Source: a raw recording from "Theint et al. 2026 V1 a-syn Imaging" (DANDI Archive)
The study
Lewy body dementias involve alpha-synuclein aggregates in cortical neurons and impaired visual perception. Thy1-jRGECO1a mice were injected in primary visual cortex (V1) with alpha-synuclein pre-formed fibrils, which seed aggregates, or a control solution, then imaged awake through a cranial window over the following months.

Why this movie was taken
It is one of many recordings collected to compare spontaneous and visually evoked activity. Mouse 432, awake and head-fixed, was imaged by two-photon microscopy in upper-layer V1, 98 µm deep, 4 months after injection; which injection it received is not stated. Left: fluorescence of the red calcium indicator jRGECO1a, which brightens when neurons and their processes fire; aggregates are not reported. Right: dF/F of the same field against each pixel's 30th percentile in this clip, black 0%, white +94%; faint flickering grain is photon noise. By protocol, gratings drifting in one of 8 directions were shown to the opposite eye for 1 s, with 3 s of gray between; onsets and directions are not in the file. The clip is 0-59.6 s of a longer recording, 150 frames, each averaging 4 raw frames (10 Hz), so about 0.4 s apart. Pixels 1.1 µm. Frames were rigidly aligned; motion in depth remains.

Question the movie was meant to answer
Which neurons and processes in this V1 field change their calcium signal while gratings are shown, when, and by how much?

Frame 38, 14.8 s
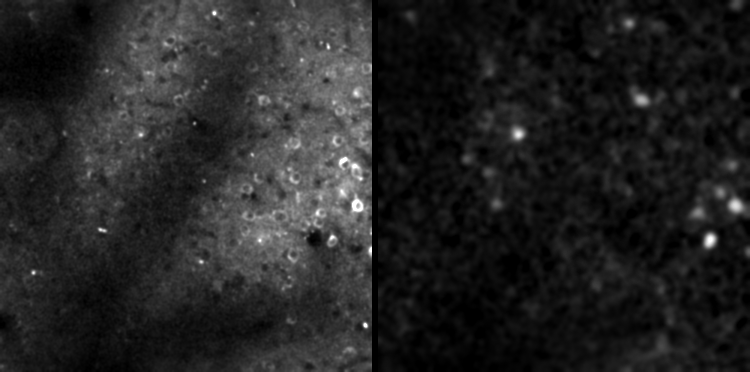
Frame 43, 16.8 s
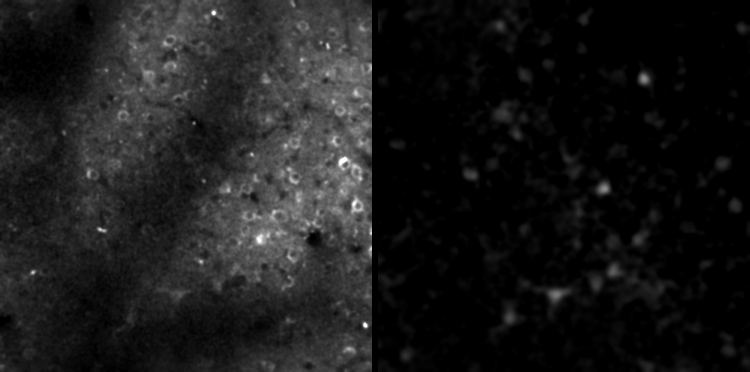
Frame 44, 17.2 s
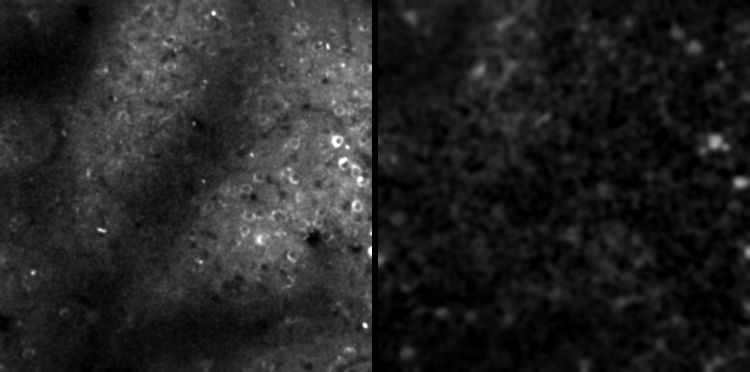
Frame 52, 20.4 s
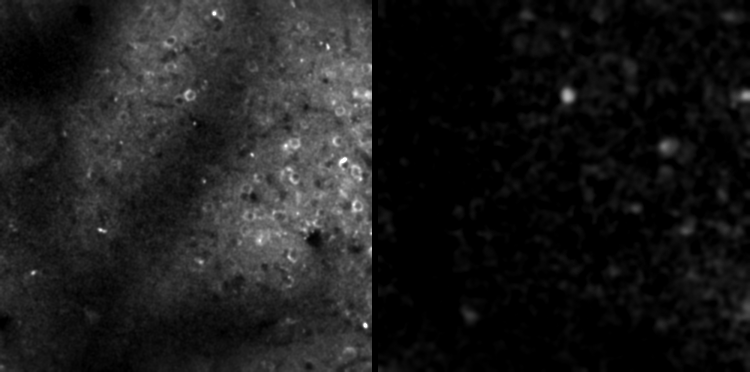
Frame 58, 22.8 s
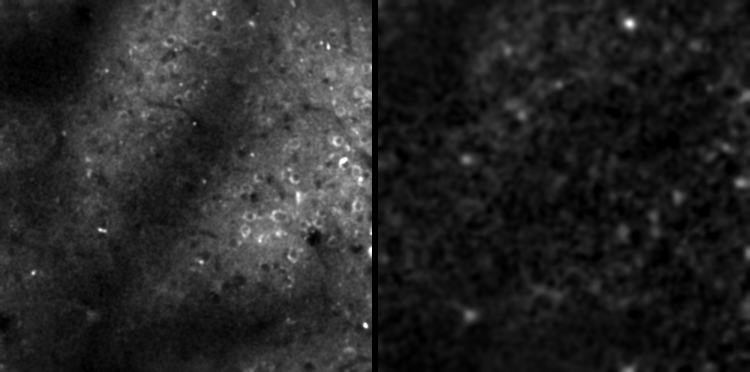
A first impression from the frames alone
The same scattered group of cells is active at 13.6 s and again at 45.6 s, exactly 32.0 s apart. Frames show four matching positions active at 13.6 and 45.6 s: the upper-central cell, the right-hand neuron with the same small spot at its lower right, the neighbouring right-edge cell, and the lower right-edge cell. The lower right-edge cell saturates and stays high for more than one frame in both events. The notes treat these episodes as unrelated. Eight directions at 4 s each would take 32 s, so an ordered sequence would repeat a stimulus at this interval; the background does not say the order was fixed. Both events also come about 0.8 s before the 4 s series counted from 2.4 s. The match is imperfect: the right-hand neuron is weak at 13.6 s and saturated at 45.6 s, and the central soma and right-hand pair join only at 13.6 s. A spontaneously reactivated ensemble is the main alternative.

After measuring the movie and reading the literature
Four cells co-fire repeatedly, not only 32 s apart
Four scattered nerve cells in mouse visual cortex light up together at 13.6 s and 45.6 s, but also near 2, 18 and 33 s; together they follow the 4-second rhythm of the gratings, and whether the 32-second match means that one picture came back cannot be settled from this clip.

What cannot be tested comes first. There is no stimulus log, the clip is 60 of 150 s, and the source preprint could not be opened. Cause is therefore inference.

Seen: four of four cells near the upper centre and right edge brighten at 13.6 and 45.6 s. The rises sit on somata, survive ring subtraction, and no frame is duplicated. After each cell's 4 s average is removed, the four-cell patterns of these two trials match at r=0.53, rank 2 of 105 pairs, rank 1-6 over ten window choices. That favours the first reader, though this pair was picked because it matched.

The pair is not singular. The four are jointly active in five episodes, near 2, 13.6, 18, 33 and 45.6 s. As a group they follow the 4 s rhythm of the gratings: 0.252 Hz is the largest of 274 frequencies, and the fold holds without the two reported trials (p=0.005) and after regressing field brightness. They also co-fire more than that rhythm predicts, including without those trials (3 v 0.41 frames, p=0.013). Limits: held out, only C and D lock singly; a Rayleigh test of group peaks failed (p about 0.14); and 17% of background spots pass the lock test, against 43% of cells, so part of the rhythm is field-wide.

Does a direction return every 32 s? For the dataset it is plausible: trial patterns eight apart rank first or second of eleven lags in five of five grating movies in one pipeline, p<0.05 in three, and fourth in the one spontaneous movie, from another mouse. An earlier pipeline gave ranks 4, 1, 1, 1, 3, and frame-level tests were mixed. For these four cells the evidence is split: two of five tolerant episodes have a 32 s partner (p=0.076), strict frames one (p=0.39), only 5 of 30 threshold and window choices fall below 0.05, and outside the reported pair 32 s is no better than other lags. The rest of the field does not repeat between the two trials (r=-0.10).

Could processing cause it? Four-frame averaging blurs timing by 0.4 s and display white compresses B and D; neither creates separate somatic rises. The 60 s excerpt leaves seven trial pairs at 32 s, the main weakness.

Nearest known work, PMC5955581, already describes variable, co-fluctuating V1 responses to gratings and a preserved order. Nothing new is established. Most likely: grating-locked cells with shared gain (about 60%), with a repeated direction possible (about 30%).

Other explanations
(1) One direction returns every 32 s and recruits these cells: about 30%; compatible with shared gain. For: pair pattern rank 1-6; 2 of the 5 tolerant episodes' first members have partners at 32 s (trials 0-8 and 3-11; chance 0.66 pairs, p=0.076); population similarity at 32 s is high in several grating movies (Fisher about 4e-6 over five p, with the observed zero entered as 1e-4). Against: strict frames give 1 pair, p=0.39; across 3 thresholds x 10 window starts p runs 0.01 to 0.70, 5 of 30 below 0.05, the smallest including a decaying B transient at a trial boundary; apart from the reported pair, lag-32 s correlation is -0.12 to 0.01, about equal to other lags (-0.06); A-D lag-8 p=0.14; group amplitude r=0.05 at 32 s over only 7 pairs; whole-field match -0.10. The 18 s episode has 3 of 4 cells, not four, in the trial at 49.6 s; 41.6 s has none at 9.6 s.
(2) Spontaneous ensemble: about 8%. For: pairwise r stays 0.36 after the 4 s template is removed. Against: group 4 s lock.
(3) Focus shift, light leak, splice: about 2% for the events, since rises are confined to somata and no frame repeats; but a field-wide 4 s component is real.

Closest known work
Nearest: PMC5955581 (Dechery and MacLean 2018, passages opened). Same: awake mouse L2/3 V1, gratings, highly variable single trials, co-fluctuation across neurons (partly with running), grating order preserved between blocks. Differs: 12 directions for 5 s, 24-33 repeats, running recorded, no synuclein. What is left as new: nothing established. PMC8376248 (opened passages): V1 ensembles recur over weeks; one direction per mouse. PMC6181368 (opened passages): Thy1-jRGECO1a V1 cells respond to gratings in 8 directions, in anesthetized mice; no group recurrence in the passages read. PMC8643497 (opened passages): raised correlation during whisking after fibrils; another area, and mouse 432's injection is unknown.

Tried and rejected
Raw frame similarity put 32.0 s first of 101 lags in the main movie, but it mixes in each cell's 4 s rhythm; with the template removed it is -0.024 and -0.013, z=0.4. Pipelines disagree on the main movie's 32 s trial rank: somata 4 (p=0.12), neuropil grid 6 (p=0.46), somata 1 (p=0.066). Frame-level lag 32 s in the other gratings was z=1.74, 0.46, 0.19, -0.14, though in a check it was the top lag for 2 of 4. Neuropil-grid p in the other gratings: 0.014, 0.07, 0.07, 0.03. The a check shuffle favours lag 8 because detrending depresses lags 1-2.
Active-set overlap of the two windows: 0 shared (list missed A and D), then Jaccard 0.14, 76th percentile of windows, but it still missed A (nearest site 12 px) and did not flag B: neither null counts. The 'A-D only' result in a check used the wrong sites and is dropped; a check replaces it. All-four trial-maximum p=0.0075 is dropped as boundary-sensitive.

